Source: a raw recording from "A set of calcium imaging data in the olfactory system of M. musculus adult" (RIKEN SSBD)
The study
The authors use in vivo two-photon GCaMP imaging of sensory neurons, their axon terminals in glomeruli, and mitral/tufted cells, to compare activity during nasal airflow and during odors at several dilutions.

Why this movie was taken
It is one of a series of trials pairing two odors (guaiacol, acetophenone) with periodic or continuous airflow. Here: acetophenone 1:100 with periodic airflow, one artificial sniff per 0.6 s (labels inferred from the file). The signal is thought to be from mitral/tufted dendrites in glomeruli; the GCaMP variant is not recorded. Both panels show the same 509 x 24 µm strip, about 0.66 µm per displayed pixel. Top: fluorescence (gray). Bottom: dF/F against the mean of 47-52 s (black no change, red +30%, yellow +80%, white +150% or more, blue -25%, cyan -50%), blurred by 4 µm. 207 frames, 0.106 s apart, each the mean of 3 scans, from 47.0 to 68.8 s of a 76 s recording. Odor time is not recorded; onset near 54 s is inferred from other sampled trials. No motion or bleaching correction, so tissue movement can also produce colour changes.

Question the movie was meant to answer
Does fluorescence in this strip change with the odor or with the sniff cycle under periodic airflow, and if so where and when?

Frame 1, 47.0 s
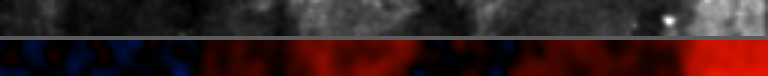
The strip crosses several glomeruli of the olfactory bulb, where the axons of sensory neurons sharing one odorant receptor release glutamate onto the dendritic tufts of mitral and tufted cells. Here GCaMP probably fills those tufts, so its fluorescence reports calcium entering through glutamate receptors and voltage-gated channels, smoothed by the sensor's slow decay. From other work, many olfactory sensory neurons also respond to the pressure of airflow, and periglomerular and short-axon cells inhibit the tufts and shape the timing of each response. Acetophenone should recruit only some glomeruli, and the trial asks whether it adds to, resets or masks any rhythm driven by the 0.6 s artificial sniffs.

This is about 7 s before the inferred odor onset, yet the tufts are not uniformly quiet. The bright glomerulus at one end of the strip stands roughly 30% above its own 47-52 s mean, and a broad mid-strip glomerulus is more modestly raised, while the dim neuropil at the opposite end shows only weak, patchy deviations close to noise. Such glomerulus-sized differences suggest calcium from an airflow-driven or spontaneous burst. One frame cannot separate that from slow drift or tissue movement; repetition every 0.6 s would favor sniff coupling.

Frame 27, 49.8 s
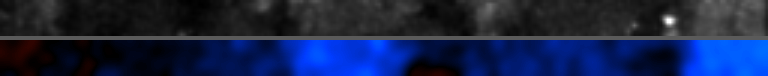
The tufts of several glomeruli are cycling with the airflow before odor: calcium probably rises as each artificial sniff drives sensory-neuron glutamate release, then clears. The bright end glomerulus swings through a full cycle on every sniff, peaking near +25% at about 47.0, 47.6, 48.2, 48.8 and 49.4 s and falling to between -25 and -30% in between, most recently at 49.8 s. This regular 0.6 s repeat favors sniff coupling over the slow drift considered earlier. The negative values are troughs below a mean that includes peaks, so they need not mean inhibition.

The glomeruli differ in phase as well as amplitude. The mid-strip tufts swing about +/-20% and run some 0.05 s behind: at 48.4 s they are still raised while the end glomerulus has returned to its mean. Receptor sensitivity or periglomerular inhibition could set this lag. The small bright spot stays in place and steady, arguing against lateral movement, though axial motion remains possible.

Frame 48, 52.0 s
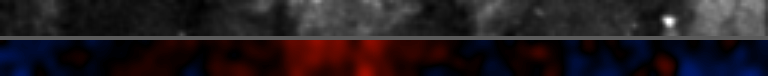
The glomeruli keep cycling with the airflow before odor, each at its own phase. The end glomerulus again fits the earlier cycle: deep trough at 49.8 s, back above +25% about 0.2 s later, and then a fall lasting nearly 0.4 s. This suggests a fast glutamate-driven calcium rise and slower clearance by the tufts.

The broad mid-strip tufts share that trough and the 51.2 s high, but are still slightly raised (about +5 to +10%) at 50.2 and 52.0 s while the end glomerulus has fallen to or below its mean, supporting the slightly later phase proposed before. The cycles are very regular from sniff to sniff, as expected if each air pulse resets the input. A narrow neighboring glomerulus is lowest at 50.5 and 51.7 s, when the end glomerulus is already refilling, so its whole cycle runs about 0.1 s late. Input timing or periglomerular inhibition could set these lags. Opposite changes in adjacent glomeruli argue against a common axial shift as the only cause.

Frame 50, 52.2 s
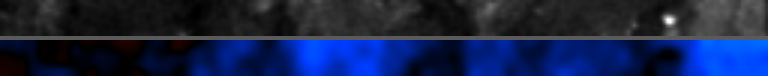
The glomeruli reach the trough of the airflow cycle together, their tuft calcium probably cleared between bursts of sensory-neuron input. The broad mid-strip tufts, which peaked at nearly +30% at 51.9 s, pass +10% at 52.0 s and -10% at 52.1 s to reach about -23% at 52.2 s. The end glomerulus, already slightly low at 52.0 s, drops to about -28%. This comes 2.4 s, or four sniffs, after the 49.8 s trough, strengthening the case for airflow coupling before odor. The two glomeruli thus nearly share a trough although the mid-strip one stays raised a little longer.

The mid-strip fall takes about 0.3 s, much like that of the end glomerulus, so slower clearance after a fast rise can describe both and no movement is needed to explain its speed. The dim neuropil at the opposite end barely changes and the bright spot stays in place and steady, arguing against a uniform brightness loss or lateral shift, but not a small axial one.

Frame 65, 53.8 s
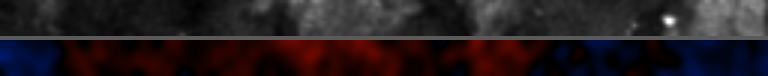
The tufts still follow the airflow, with no sustained rise that would suggest an acetophenone response yet. The end glomerulus swings from about -28% at 52.2 s to +26% at 52.4 s and back to -28% by 52.7 s, then reaches about +25% at 52.9 and 53.6 s and is just below its mean at 53.8 s. These samples repeat the earlier cycle: a fast rise after the shared trough, then a slower fall.

The mid-strip tufts run later. They are only near their mean at 52.9 s, when the end glomerulus is high, and remain slightly raised, near +8%, at 53.8 s, when it has fallen. The narrow neighboring glomerulus is also raised at 52.5 and 53.8 s but flat at 52.9 and 53.6 s, so it lags further. Slower receptor input or local inhibition could cause these delays.

The far end shows only shallow dips of about 5% at 52.5 and 53.8 s, close to its noise, and the dim neuropil beside it stays flat, so neither takes a clear part in the airflow rhythm.

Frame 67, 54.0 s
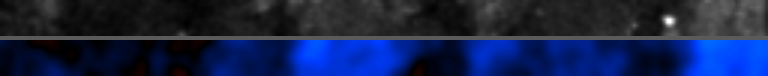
The glomeruli fall into their shared trough on schedule, probably because tuft calcium clears between bursts of airflow-driven sensory input. This comes 1.8 s, or three sniffs, after the 52.2 s trough. The broad mid-strip tufts step down from about +8% through -11% to -22% in 0.2 s. The end glomerulus, already just below its mean, falls mostly in the first step and then to about -27%.

The narrow neighboring glomerulus falls with them, from about +8% to -16%, but reaches its low later in the cycle, as in earlier sniffs, so its delay affects the trough as well as the rise. That favors delayed sensory input over an inhibitory cutoff shared by all glomeruli, though both could act. The far-end neuropil does not join and stays within a few percent of its mean, so a uniform axial shift would not explain the pattern.

Although 54 s is the inferred odor onset, a trough at the expected phase and of the usual depth is no evidence of acetophenone-evoked inhibition. A response would show as a change in the coming cycles.

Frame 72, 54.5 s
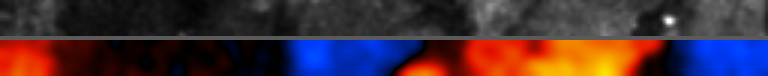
Acetophenone has probably reached the epithelium, because tufts that had little part in the airflow rhythm now take up calcium. Between 54.4 and 54.5 s, a broad territory between the mid-strip and end glomeruli jumps from slightly below its mean to about +60%, and the narrow glomerulus along its border to about +35%. A small adjoining patch and the extreme opposite end of the strip rise by about 30-45%. That end thus holds a responsive glomerulus, not just the dim neuropil I described; most of the tissue beside it stays near baseline. The timing fits the inferred onset, but one frame cannot show whether the response lasts.

The airflow-driven glomeruli are not yet recruited. The end one peaks near +26% at 54.2 s and falls to about -23%; the mid-strip one reaches about +8% and drops to -20%. Both were equally low one sniff earlier, at 53.9-54.0 s, so these are their ordinary troughs and give no sign of odor-driven lateral inhibition. Opposite changes in neighboring glomeruli, with the bright spot steady, argue against tissue movement.

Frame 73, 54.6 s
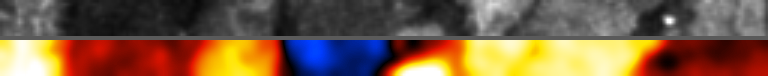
Acetophenone is now driving strong calcium entry in a subset of glomeruli, confirming that the rise at 54.5 s was not a single-frame fluctuation. The broad territory between the mid-strip and end glomeruli climbs to about +110-120%, the glomerulus at the opposite end to about +130%, and the small adjoining patch to +150% or more, where the display saturates.

A further glomerulus, across the mid-strip one from that territory, joins about 0.1 s later, jumping from baseline to about +70%. Its receptors may be less sensitive, or inhibition may delay its tufts. The dim tissue beside it has risen only about 20%, either a later response or scattered signal.

The bright end glomerulus climbs from about -23% to +14%, roughly 30 points above what its airflow rhythm gives at this moment, just after a trough. Odor may therefore be weakly exciting it or hastening its rise. The mid-strip tufts stay near -15%, as their own trough predicts, and show no inhibition. Such selective changes beside a steady bright spot are hard to explain by movement.

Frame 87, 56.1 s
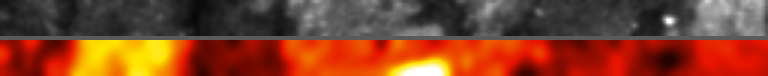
The glomeruli split their acetophenone responses into a transient, a sustained component and an amplified rhythm. Calcium in the first responders, the far-end glomerulus and the broad territory, decays from above +100% to about +20% over 1.5 s, with little sniff modulation. The further glomerulus fades faster, through peaks of about +80, +65 and +30%. Receptor adaptation, presynaptic inhibition or falling odor concentration could explain this; the small adjoining patch, at or above +150% except for dips at 55.1 and 55.7 s, argues against a uniform loss of odor.

The dim neuropil now cycles: about +70-90% at 54.8, 55.4 and 56.1 s, about +25% at 55.1 and 55.9 s. This is one 0.6 s rhythm, so it holds a responsive glomerulus. The mid-strip tufts reach about +54, +84 and +41% in successive sniffs, up to three times their pre-odor highs, with the first two troughs lifted to near zero: a brief odor response on top of the airflow rhythm. Each sniff probably delivers odor and airflow drive together.

The bright end glomerulus keeps its airflow timing but peaks higher, at +41 to +48%, so acetophenone enhances its response too.

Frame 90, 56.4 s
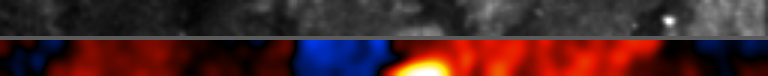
The rhythmic glomeruli empty of calcium after the sniff at staggered times, while the broad territory, no longer falling steeply, holds near +25-30%. The bright end glomerulus falls from about +29% at 56.1 s to -21% at 56.3 s and is back at its mean by 56.4 s, exactly where its pre-odor rhythm places the trough. Odor therefore raises its calcium without moving its timing, as expected if odor and air reach its receptors in the same pulse.

The mid-strip tufts drop from +41% to about -7% and on to -13% at 56.4 s, about 0.1 s after the end glomerulus bottoms. Their trough was near zero in the first two odor sniffs, so the extra calcium that odor added there was brief. The cycling dim glomerulus also empties late, from above +70% to about +14%.

The small patch dips to about +95% at 56.3 s and recovers at once, its third dip in three sniffs, so sniff modulation sits atop its strong drive. The opposing changes at 56.4 s, with the end glomerulus refilling while its neighbors still empty, argue against axial movement alone.

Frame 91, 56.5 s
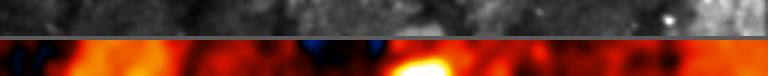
Several glomeruli take up calcium together as the next sniff probably brings odor and airflow drive. The bright end glomerulus climbs from its mean at 56.4 s to about +44%, well above its pre-odor highs of about +25%. This is its third successive odor sniff with an enlarged peak, so acetophenone probably excites it, although its strong airflow rhythm partly hides this. The rise follows the trough by 0.2 s, as it did before odor, so the sniff still sets the timing.

The cycling dim glomerulus also jumps, from about +14% to +50%. The mid-strip tufts only recover from -13% to near their mean, keeping their later phase.

The broad territory eases from above +25% to roughly +17%, opposite to its neighbors, arguing against a shared axial shift; its adaptation or inhibition probably continues. The far-end glomerulus stays near its mean, so its strong early response has proved transient, while the small patch regains its full drive at or above +150%.

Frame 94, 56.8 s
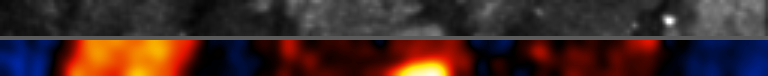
The glomeruli pass through one sniff response in sequence, their tufts probably filling with calcium and clearing at times set by receptor input and local inhibition. The bright end glomerulus holds near +48% at 56.6 s, then falls through about +20% to -8% at 56.8 s, on its usual schedule and not yet at its trough. The mid-strip tufts lag by about 0.1 s, jumping from near their mean to +31-32% at 56.6-56.7 s before dropping to about +7%. That lag is roughly double the one before odor, so odor may delay their input or strengthen early inhibition. The cycling dim glomerulus peaks with them, near +84%, and declines to about +50%.

The broad territory sinks below +10%, and the narrow glomerulus at its border reaches its mean, so this response is mostly a slow decay, probably adaptation or inhibition. The far-end glomerulus falls to about -10%, just below its pre-odor range, hinting at suppression after its transient. The small patch stays strongly driven. Such staggered, opposite changes are hard to explain by a shared axial movement.

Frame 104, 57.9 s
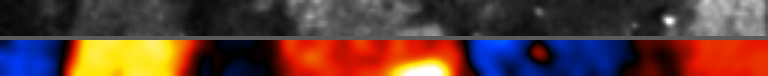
Glomeruli that responded early to acetophenone are now sinking below their pre-odor calcium level, while others still answer every sniff. The narrow glomerulus bordering the patch is near -20% from 57.5 s; the broad territory beside it passes through its mean and reaches only about -11% by 57.9 s; the far-end glomerulus slides from -10% to about -20%. The border glomerulus and the territory have also almost lost the airflow rhythm of +/-11% that they had before odor, so they probably no longer receive the usual sniff drive. In other work, suppressed calcium in mitral/tufted cells nearly always came with reduced glutamate input (PMC8059884), which fits adaptation of their sensory axons; lateral inhibition or afterhyperpolarization could add to it. Bleaching is less likely, since neighbors still reach high peaks.

The cycling dim glomerulus swings between about +25% and +85-90%, so odor delivery evidently continues. The small patch also stays strongly driven, dipping once per sniff. The bright end glomerulus peaks first (above +50% at 57.2 and 57.8 s), and the mid-strip tufts reach about +33% some 0.1 s later, keeping their lag.

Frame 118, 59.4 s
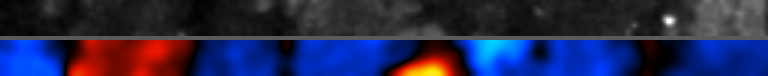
Acetophenone and airflow still drive a rhythm in some glomeruli while suppression deepens in others. The cycling dim glomerulus swings between peaks of about +80% (58.4, 59.1 s) and troughs of +20-25%, its peaks a little lower than the +90% it reached early in the odor, so adaptation there is slight. The small patch repeats its rhythm, dropping from near +150% to about +90% at 58.1 and 58.7 s and to +75% at 59.4 s without losing its sustained drive.

The narrow glomerulus bordering that patch sinks further, to about -33%, while the broad territory stays near -18%. This difference could reflect lateral inhibition from the strongly driven neighbor, but the border glomerulus may simply have lost more of its baseline input. The far-end glomerulus also remains low, near -25%.

The bright end glomerulus still rises first: +20% at 58.9 s while the mid-strip tufts are near -14%. Its peaks stay near +50% and on the original airflow timing, so odor continues to strengthen this response without shifting it, while the mid-strip tufts follow about 0.1 s later.

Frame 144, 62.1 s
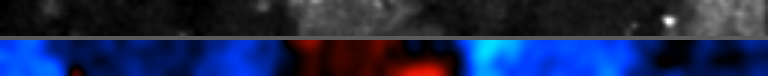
The acetophenone drive has probably ended, because the cycling dim glomerulus stops taking up calcium. Its tufts reach about +74% at 59.7 s and +66% at 60.3 s, fall below their mean by 60.9 s, then stay near -10%. The same sniff phase gives +66% at 60.3 s but about -8% at 62.1 s, so the loss is not merely a trough.

The airflow-driven glomeruli then miss a beat. The end one stays near -30% at 60.8 s, when its rhythm predicts a peak, and sinks to -44% at 61.2 s; the mid-strip tufts barely rise. Both return weakly by 61.4-62.1 s, to about +6-8%. This is probably a brief suppression after odor offset, such as receptor refractoriness or inhibition; an interruption of the air pulses would look similar here.

The small patch falls to about +10% by 61.0 s yet rebounds to about +125% at 61.7 s, when the end glomerulus is in a trough, whereas during odor the two rose together. The border glomerulus stays near -40% even as the patch weakens. This weakens my lateral-inhibition idea and favors lost baseline input, though slow inhibition remains possible.

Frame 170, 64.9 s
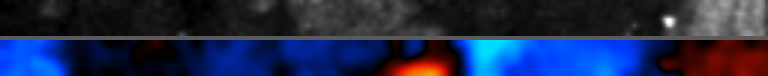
The tufts have returned to airflow-driven cycling, probably because acetophenone no longer dominates their sensory input. The bright end glomerulus recovers step by step, its peaks growing from about +14% at 62.6 s to +25% at 64.4 s, with troughs near -32% (63.5 s). The mid-strip tufts lag by about 0.07 s and reach only about +5-13% (62.7, 63.9, 64.5 s), so both rhythms are still rebuilding after the odor. The dim glomerulus that cycled during odor stays close to baseline, supporting odor offset.

The small patch still swings widely, from about +120% at 62.9 and 63.5 s to +20-25% at 63.3 and 64.5 s. It is highest when the end glomerulus is lowest, about half a cycle later than during odor, and its 61.7 s rebound fits this rhythm. It barely cycled before odor, so exposure has left its receptors responsive to a late part of the air cycle, perhaps through lingering odor.

The broad territory (about -30%), border glomerulus (-40%) and far-end glomerulus (-28%) show no recovery and almost no cycling. Losing both level and rhythm suggests lost baseline input or slow inhibition; axial drift remains possible but should affect the recovering neighbors too.

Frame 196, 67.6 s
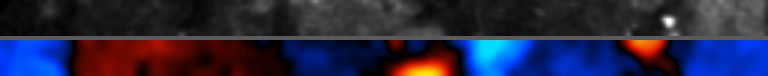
The tufts stay in airflow-driven cycling, with different glomeruli filling at different points in each sniff. The bright end glomerulus has regained its pre-odor swing, from about +25-30% (65.5, 66.1, 66.8, 67.3 s) to nearly -30%. The mid-strip tufts rise on every sniff, about 0.07 s later, to between +10 and +22% (the highest at 66.3 s), so their rhythm is close to its pre-odor size and lag.

The dim glomerulus regains a weak rhythm, about +10-14% late in the cycle and near zero early, perhaps from airflow or residual odor. The small patch repeats its late cycle, but its peaks fade from about +100% at 65.3 s to +70% at 67.6 s, as if a residual drive were waning.

The far-end glomerulus (-27%) and the border glomerulus (-40%) remain suppressed. The remaining territory begins to cycle again late in the sniff, easing to about -14% at 67.6 s. Tissue near the bright spot joins the late group with a growing rhythm, about +16% at 65.7 s, +31% at 66.4 s and +54% at 67.5 s. Its repetition on successive sniffs favors recovering or newly recruited activity over a single movement, though airflow-linked motion could add to it.

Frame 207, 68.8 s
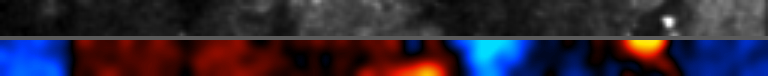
The glomeruli finish the recording locked to airflow, in two groups with nearly opposite timing. The bright end glomerulus rises early (about +30% at 68.6 s) and the mid-strip tufts follow by about 0.1 s (about +14% at 68.1 and 68.7 s); both are near -20% at 68.4 s. The small patch falls to about +10-17% when these are high, then rebounds to about +70% at 68.3 s and +55% at 68.8 s.

The tissue near the bright spot follows close to the patch's phase (about +65-75% at 68.2 and 68.8 s, below +20% at 68.6 s), so its growing response is part of the sniff rhythm. The broad territory away from the border cycles in this late phase too, from about -25% to near its mean at 68.8 s. Before odor it peaked early, so the drive now returning differs in timing from the one it lost.

Different receptor input or inhibition could set these opposing phases, though airflow-linked axial movement may contribute. The border glomerulus (about -40%) and far-end glomerulus (about -26%) show no recovery, so suppression outlasts acetophenone there, while sniff-coupled activity persists elsewhere.

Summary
Sensory axons release glutamate onto mitral/tufted tufts in glomeruli, and GCaMP probably reports the resulting calcium. Before odor (47-54 s), the bright end glomerulus (+25 to -30%) and mid-strip tufts (about +/-20%, 0.05 s later) cycled on every 0.6 s sniff. From 54.5 s, near the inferred acetophenone onset, calcium rose in the broad territory, its border glomerulus, the small patch and the far-end glomerulus, exceeding +100% by 54.6 s. All but the patch decayed within about 2-3 s, sinking below their mean between 56.5 and 57.8 s and losing almost all of any airflow rhythm they had, suggesting adaptation and lost sensory drive. A dim glomerulus instead answered each sniff, its peaks easing from about +90 to +66% by 60.3 s. The mid-strip tufts gave a brief boost (+84% at 55.5 s), and the end glomerulus peaked near +50% without shifting its timing. By 60.9 s the dim glomerulus had stopped responding, probably marking odor offset; the end and mid-strip glomeruli skipped one beat, then rebuilt their airflow rhythm by about 65 s. At 68.8 s the border (-40%) and far-end (-26%) glomeruli had not recovered.

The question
Yes to both, though the odor and sniff times were not recorded. Odor-linked change is clearest at 54.5-54.6 s, when selected glomeruli rise abruptly beside others that do not. Sniff-linked change is strong before odor in the end and mid-strip glomeruli (a 0.6 s rhythm explains over 90% of their variation) and during odor in the dim glomerulus (high at 54.8, 55.4, 56.1 s; low at 55.1, 55.9 s). A repeat acetophenone trial shows the same sequence. In a continuous-airflow trial the pre-odor rhythm is nearly absent, but the dim and end glomeruli still pulse at 0.6 s during acetophenone, so the odor pulses alone can drive a rhythm. Acetophenone thus adds a rhythm in some glomeruli, a transient in others, and lasting suppression where the transient was strongest. The imaging cannot separate receptor adaptation from inhibition.

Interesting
1. The border and far-end glomeruli stay suppressed at least 8 s after probable odor offset, and the border glomerulus and adjoining territory lose an airflow rhythm they had before (the territory partly regains a late one). Confidence in the suppression is high: the repeat and the continuous-airflow acetophenone trials show it in the same places, guaiacol trials do not, and lateral drift is negligible, so slow axial drift is an unlikely main cause. Confidence in the cause is moderate. In other work, suppressed mitral/tufted calcium usually accompanies reduced glutamate input (PMC8059884), favoring lost sensory drive over direct inhibition. Test with sensory-axon or glutamate imaging and GABA-B blockade.

2. After odor, the small patch and tissue near the bright spot cycle nearly opposite to the end glomerulus, although during odor the patch rose with it. The repeat trial agrees, and with continuous airflow the patch does not cycle after odor, so the late rhythm needs the air pulses. Residual odor or altered receptor timing could set it. Confidence is high for the phases, low for the cause. Test by recording airflow and odor concentration with axon and tuft calcium.

3. The dim glomerulus follows odor sniffs with only slight weakening while neighbors decay, suggesting glomerulus-specific adaptation. Confidence is high for the difference, low for the mechanism. Test with dilution series and axon imaging, with and without blocking presynaptic inhibition.

